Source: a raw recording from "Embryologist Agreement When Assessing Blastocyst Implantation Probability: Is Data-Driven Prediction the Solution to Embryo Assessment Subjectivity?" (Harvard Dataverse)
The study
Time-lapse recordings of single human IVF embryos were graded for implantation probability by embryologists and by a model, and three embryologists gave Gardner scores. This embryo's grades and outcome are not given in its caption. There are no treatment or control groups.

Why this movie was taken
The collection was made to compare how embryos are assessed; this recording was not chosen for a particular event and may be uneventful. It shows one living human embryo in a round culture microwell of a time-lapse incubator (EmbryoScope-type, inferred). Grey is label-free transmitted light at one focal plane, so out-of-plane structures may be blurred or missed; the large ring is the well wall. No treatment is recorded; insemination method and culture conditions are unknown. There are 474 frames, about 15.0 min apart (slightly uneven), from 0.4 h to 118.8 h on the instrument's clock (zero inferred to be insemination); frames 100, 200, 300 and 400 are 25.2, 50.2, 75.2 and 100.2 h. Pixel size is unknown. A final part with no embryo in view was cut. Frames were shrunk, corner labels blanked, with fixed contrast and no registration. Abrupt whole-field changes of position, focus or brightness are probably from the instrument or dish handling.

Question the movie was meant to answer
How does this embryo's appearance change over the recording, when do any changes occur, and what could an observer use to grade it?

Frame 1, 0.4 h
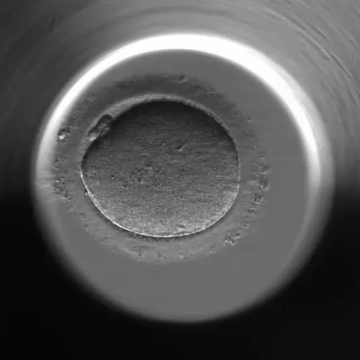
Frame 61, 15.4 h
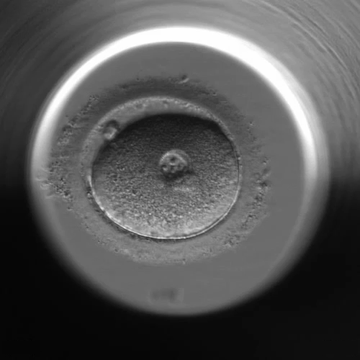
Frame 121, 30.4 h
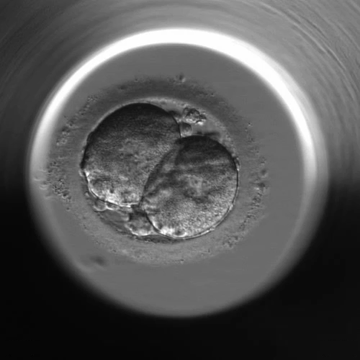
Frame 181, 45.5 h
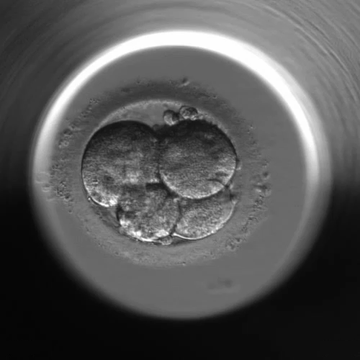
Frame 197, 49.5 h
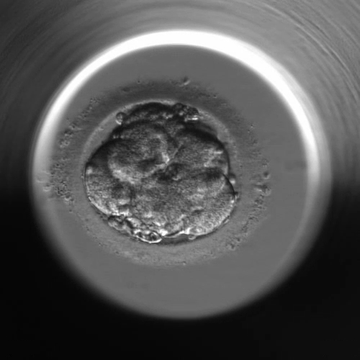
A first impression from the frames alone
A fixed central shadow precedes the pronucleus and outlasts it: possibly an out-of-plane second polar body. Seen: a short dark-and-bright shadow is present near the cell centre at 3.7 h, before any pronucleus. It keeps almost the same place at 7.2-17.2 h while the crisp pronucleus moves in to lie beside it. It is still visible as a faint oval or streak at 20.7 h, when the crisp pronucleus has gone. This conflicts with my note that both outlines were lost together, and a structure that outlives envelope breakdown is hard to read as a pronucleus. Known: the second polar body is normally extruded a few hours after insemination. Inference: a body just above or below the egg could refract light and give this fixed shadow, accounting for the 'missing' second polar body. Alternatives are a cortical dimple, an organelle-poor zone where the pronuclei met, or a second pronucleus breaking down slightly later. The overlapping second outline at 17.9-20.4 h should be rechecked, because it supported the two-pronuclear reading.

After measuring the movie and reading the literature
Shadow is probably an out-of-focus second polar body
In one fertilised human egg, a small shadow appears over the middle about 3 hours in, stays while two nuclei form and vanish, and is still there at the first division, so it is probably the second polar body lying out of focus, although the one view available cannot prove that.

Two tests the claim needs are missing. Other focal planes are not in this deposit, and tracking of cytoplasm against cortex gave no answer. The identity of the shadow is therefore inferred, in one embryo.

At fertilisation a human egg expels a second polar body, then forms two pronuclei that vanish before the first division. Here one polar body is seen at the rim, already present in frame 1, and no second one. The first reader suggested that a central shadow is the missing body.

The shadow is real. A scan of every frame lands on the central site in 1 of 9 frames at f1-9, 2 of 3 at f10-12, and all of f13-16. Weak precursors exist, but clear onset is f13-15, 3.4-3.9 h, before a clear pronucleus and within the published extrusion range. It drifts by about 10-18 px and changes shape, so 'fixed' is approximate.

Two pronuclei are distinct at f71-81 and both are gone at f82. The shadow is not: the scan finds it in 8 of 8 frames at f82-89. Between f13 and f81 it finds it in 48 of 69; the 21 misses, at f52-79, go to stronger pronuclear edges. Continuity there rests on a bright lower lobe that keeps its height and on a dark arc visible within pronucleus 2 at f77-81. The persisting oval is a third object, so the reader's two notes do not conflict.

Shading separates the candidates. In-focus pronuclei are bright above in 5 of 5 cases across three movies; bodies outside the cell are dark above in 4 of 4 across three movies, with one contrary reading in 31 frames. The shadow is dark above. This argues against a pronucleus or a hollow. It does not exclude a cortical bump, though reported cones are transient and this lasts about 19 h. Ellipses were placed by hand, and strongly defocused pronuclei were not tested.

Two of three other movies show an overlying body; only CDYK_1028 shows a second one arriving at about 3 h. BDQW_578 has a patch from frame 1. GCNX_867 has polar bodies at the rim and no central mark by eye, but its scan is a weak control.

The frames are native single-plane images, with no projection or averaging; compression or contrast could not create a local mark with this onset. The single plane is the reason the body is blurred and could hide other causes.

The record does not mention this; the paper was not available. The nearest paper opened, PMC6814755, marks an out-of-plane polar body in a primate zygote. What is left as new is at most the shading-sign test. I put the polar body reading at 80%: a sound but ordinary result.

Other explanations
Cortical bump, including a fertilisation cone or a mound of second polar body formation (about 8%): right sign and onset time; but it lasts about 19 h, while human cones are described as transient and rare (PMC6814755). Not excluded in one plane.
Second pronucleus or its remnant (about 4%): a distinct second pronucleus is seen and has the opposite sign (+17 to +26, f73-81); the shadow precedes it and outlasts it by about 2 h.
Cortical dimple (about 3%): a medium-filled hollow should shade opposite to the egg; this is inference from optics and was not tested on a known dimple.
Debris, fragment or first polar body material out of plane (about 3%): possible, but it arrives during the recording at the expected time.
Organelle-poor zone (about 2%): should not be present at 3.4 h and should shade like a pronucleus.
Optical, compression or display artefact (<1%): local onset in a static field, native single-plane frames, fixed contrast.

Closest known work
Nearest: PMC6814755 (passages opened). Primate zygotes; a caption marks the second polar body position as out of the focal plane, and polar bodies lie between blastomeres after cleavage, furrows forming within 30 degrees of the animal pole. Same: an out-of-plane second polar body and its relation to the furrow. Differs: non-human primates, multiplane imaging, not inferred from a shadow.
PMC11989818 (passages opened): human ICSI zygotes, extrusion times 3.6-4.0 h; 24 of 306 zygotes excluded for difficulty observing the second polar body, 9 of 94 in Study 2. Same: timing and the known difficulty. Differs: studies those that can be seen.
PMC13221487 (passages opened): human zygotes annotated for polar body, pronuclear and cleavage axes with 11 focal planes, none lost to focus. Differs: not single-plane, no shading sign.
PMC5691257 (opened): nothing specific.
Left as new: at most the use of shading sign to tell such a body from a pronucleus.

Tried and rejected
Template matching with an early-shadow template: 0.74-0.94 at f15-24, but 0.2-0.5 at f71-83, and early frames reach 0.5 by chance. Fixed-window dipole: near zero at f29-36, near zero or positive (up to +10) at f72-81, and positive (+6 to +12) at f8-12; drift and overlapping pronuclei probably explain the later gaps. Free scan: misses 21 of 69 frames at f13-81, and f12. My first draft said the scan locks from f11 without exception and finds only the rim at f3-9; f12 and f6 contradict that. CDYK second body: first single reading -9.8 is within three spreads; +2.5 at f17. Cytoplasm tracking uninformative. GCNX scans spoiled by rim or granularity. A second polar body beside the first in plane was looked for and not seen.

